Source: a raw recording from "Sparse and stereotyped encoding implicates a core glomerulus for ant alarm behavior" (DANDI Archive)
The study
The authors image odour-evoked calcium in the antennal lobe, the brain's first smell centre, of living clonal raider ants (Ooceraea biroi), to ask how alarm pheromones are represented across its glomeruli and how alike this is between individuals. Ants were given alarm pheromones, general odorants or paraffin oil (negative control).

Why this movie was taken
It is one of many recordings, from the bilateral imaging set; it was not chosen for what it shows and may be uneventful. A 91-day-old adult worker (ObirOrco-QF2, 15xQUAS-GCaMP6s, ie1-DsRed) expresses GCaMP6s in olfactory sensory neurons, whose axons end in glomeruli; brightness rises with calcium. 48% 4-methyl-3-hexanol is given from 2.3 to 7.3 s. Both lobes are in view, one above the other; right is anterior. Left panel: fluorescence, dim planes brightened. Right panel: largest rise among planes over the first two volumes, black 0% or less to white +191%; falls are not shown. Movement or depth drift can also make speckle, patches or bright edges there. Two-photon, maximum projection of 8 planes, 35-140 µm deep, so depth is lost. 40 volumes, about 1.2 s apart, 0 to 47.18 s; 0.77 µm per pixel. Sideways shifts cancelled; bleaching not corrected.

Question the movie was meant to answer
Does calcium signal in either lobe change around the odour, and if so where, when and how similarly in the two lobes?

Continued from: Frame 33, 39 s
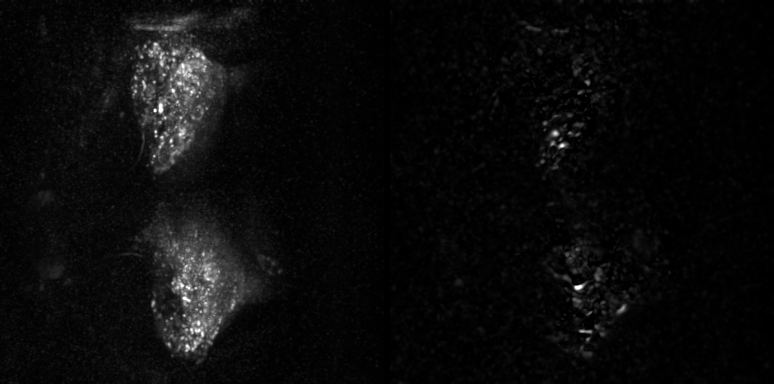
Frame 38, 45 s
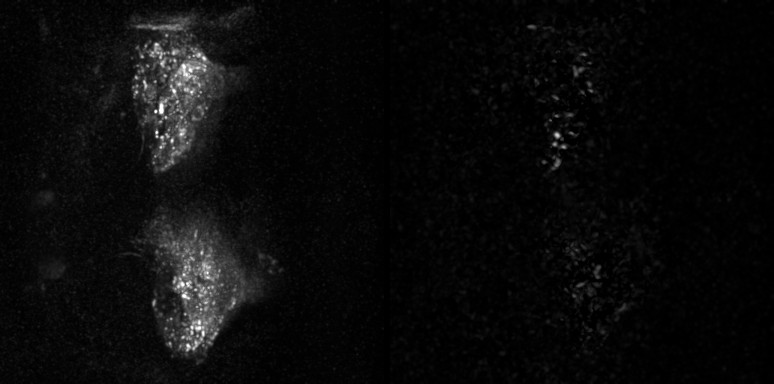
The sensory terminals have nearly returned to their resting calcium about 38 s after odour delivery ended, and neither lobe shows a convincing second response. From 40 to 42 s, when the brain is fairly still, the odour-activated rows are almost empty. In the lobe with the anterior cluster, the middle glomerulus is still a faint patch that keeps dimming through 45 s, the last of the row to clear. In the other lobe a small curved patch lies about 7 µm from where its strong anterior glomerulus was; it could be a remnant of that glomerulus or a refocused fibre.

The intense spot and margin band vanish by 40 s, again as refocused tissue would. A diffuse wedge along the midline-facing edge of the lobe with the cluster then lasts several volumes before fading by 45 s. It overlies the place where that lobe's midline-facing glomerulus responded, and it is slow enough for calcium. However, it has no partner, and a similar streak lay there at 2 s, before any glomerulus responded, so slow drift is likelier.

In the other lobe, two tiny spots near the midline strengthen by 42 s, and the brighter one persists while slanted grains flare around it at 44 s. Spontaneous activity in axonal swellings is possible, but focus could explain them too.

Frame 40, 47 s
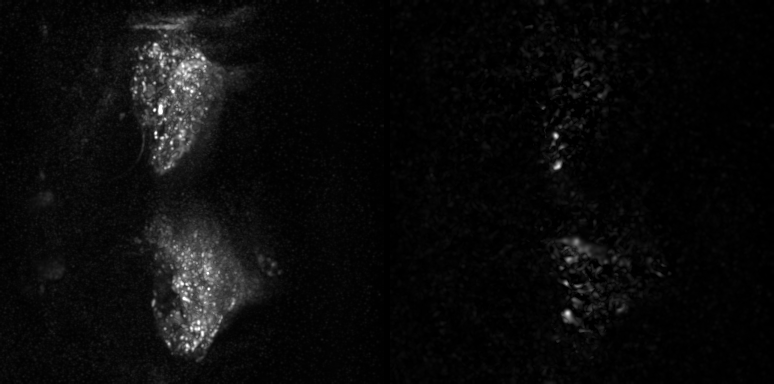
The sensory terminals end the recording close to resting calcium, about 40 s after odour delivery ended, with no convincing second response. In the lobe with the anterior cluster, the wedge along the midline-facing edge and a compact spot on the posterior margin reappear faintly at 46 s and brighten sharply at 47 s, amid widespread grains. The return of a structure seen before any odour response strengthens the refocusing explanation for the wedge. The middle glomerulus is now down to the level of the surrounding grains. The other lobe has its own shift at 46 s, when sharp grains and part of a rounded outline flare and then fade. Of its two small spots near the midline, one persists throughout while the other dims and returns, so only the first remains a plausible active axonal swelling.

Overall, the odour recruited a sparse row of anterior glomeruli in both lobes, clear by about 6 s and strongest around 10-12 s. Most of it declined from about 16 s and was largely gone by 33 s, while one middle glomerulus cleared more slowly. The rows look roughly mirrored, but lost depth and movement leave exact matches and decay times uncertain.

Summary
Olfactory sensory neurons carry odour signals from each antenna to the antennal lobe on the same side. In insects generally, axons sharing a receptor converge on one glomerulus, so an effective odour loads calcium into particular glomeruli, and GCaMP6s reports this input. Both lobes were at rest at 0 s and showed no clear response at 4 s, although odour delivery was logged from 2.3 s. By about 6 s, compact glomeruli on the anterior side of both lobes brightened together. By 10 s they formed a sparse row from near each anterior edge toward the midline. Their calcium peaked around 10-12 s and then declined at different rates: by 22 s most had lost half or more of their rise, while the middle glomerulus of one lobe kept about three quarters. Most of the response was gone by 33 s, and a remnant of that glomerulus persisted to about 45 s. Throughout, grains, margin bands and a cluster anterior to one lobe appeared and vanished within single volumes, most likely because the brain shifted or tilted.

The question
The movie answers it largely. Calcium rose in both lobes after odour onset, in a few anterior glomeruli rather than across the lobe. The 13 s frame shows it well: each lobe has a row in roughly mirrored places, the strongest patch of each lying about 90 µm from the midline, but unequal in strength. Onset was the same on the two sides to within one volume. In the same ant, paraffin oil alone evoked no such row, while a second trial of the same odour brought back the same row in both lobes, so the response belongs to the odour. The oil trial did show flashes of the anterior cluster, the spot behind the middle glomerulus and the outer margin band, which confirms that these need no odour. The 23 s and 35 s frames show how movement disturbs the decay. Exact glomerular matches, peak sizes and decay times remain uncertain because depth is lost, the brightest rises are clipped and bleaching is uncorrected.

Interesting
1. The rise began about 2.5-4 s after the logged odour onset and outlasted the logged offset by many seconds. A similar olfactometer used on this species has a 3 s delay [PMC11265976], so late arrival and lingering odour may explain part of both; continued receptor firing could explain the rest. I am fairly sure of the timing but not of the cause. A photoionisation detector at the antenna, varied pulse lengths and recordings of antennal firing would separate these.

2. The middle glomerulus of the lobe with the anterior cluster cleared calcium more slowly than its neighbours, and did so again in the second trial, so its receptor neurons probably fire longer or adapt less. It also alternated between a filled patch and a crescent (crescent at 13 s and 23 s). Its axons may end mainly in an outer shell, as in honeybees [PMC4148592]. I am fairly confident of the slow decay and less so of the shell, because movement also changes shape. Separate-plane imaging and high-resolution staining of sensory axons with a synaptic marker would test it.

3. The one-sided anterior cluster showed rings with dark centres, sometimes joined to a curved band. Trachea or neurites are likelier than cell bodies, because the sensory neurons' own cell bodies lie in the antennae. I am confident that its flashes are refocusing, but its identity is open. Anti-GFP and nuclear staining, imaging of ants lacking GCaMP, and a calcium-insensitive reference marker would help.

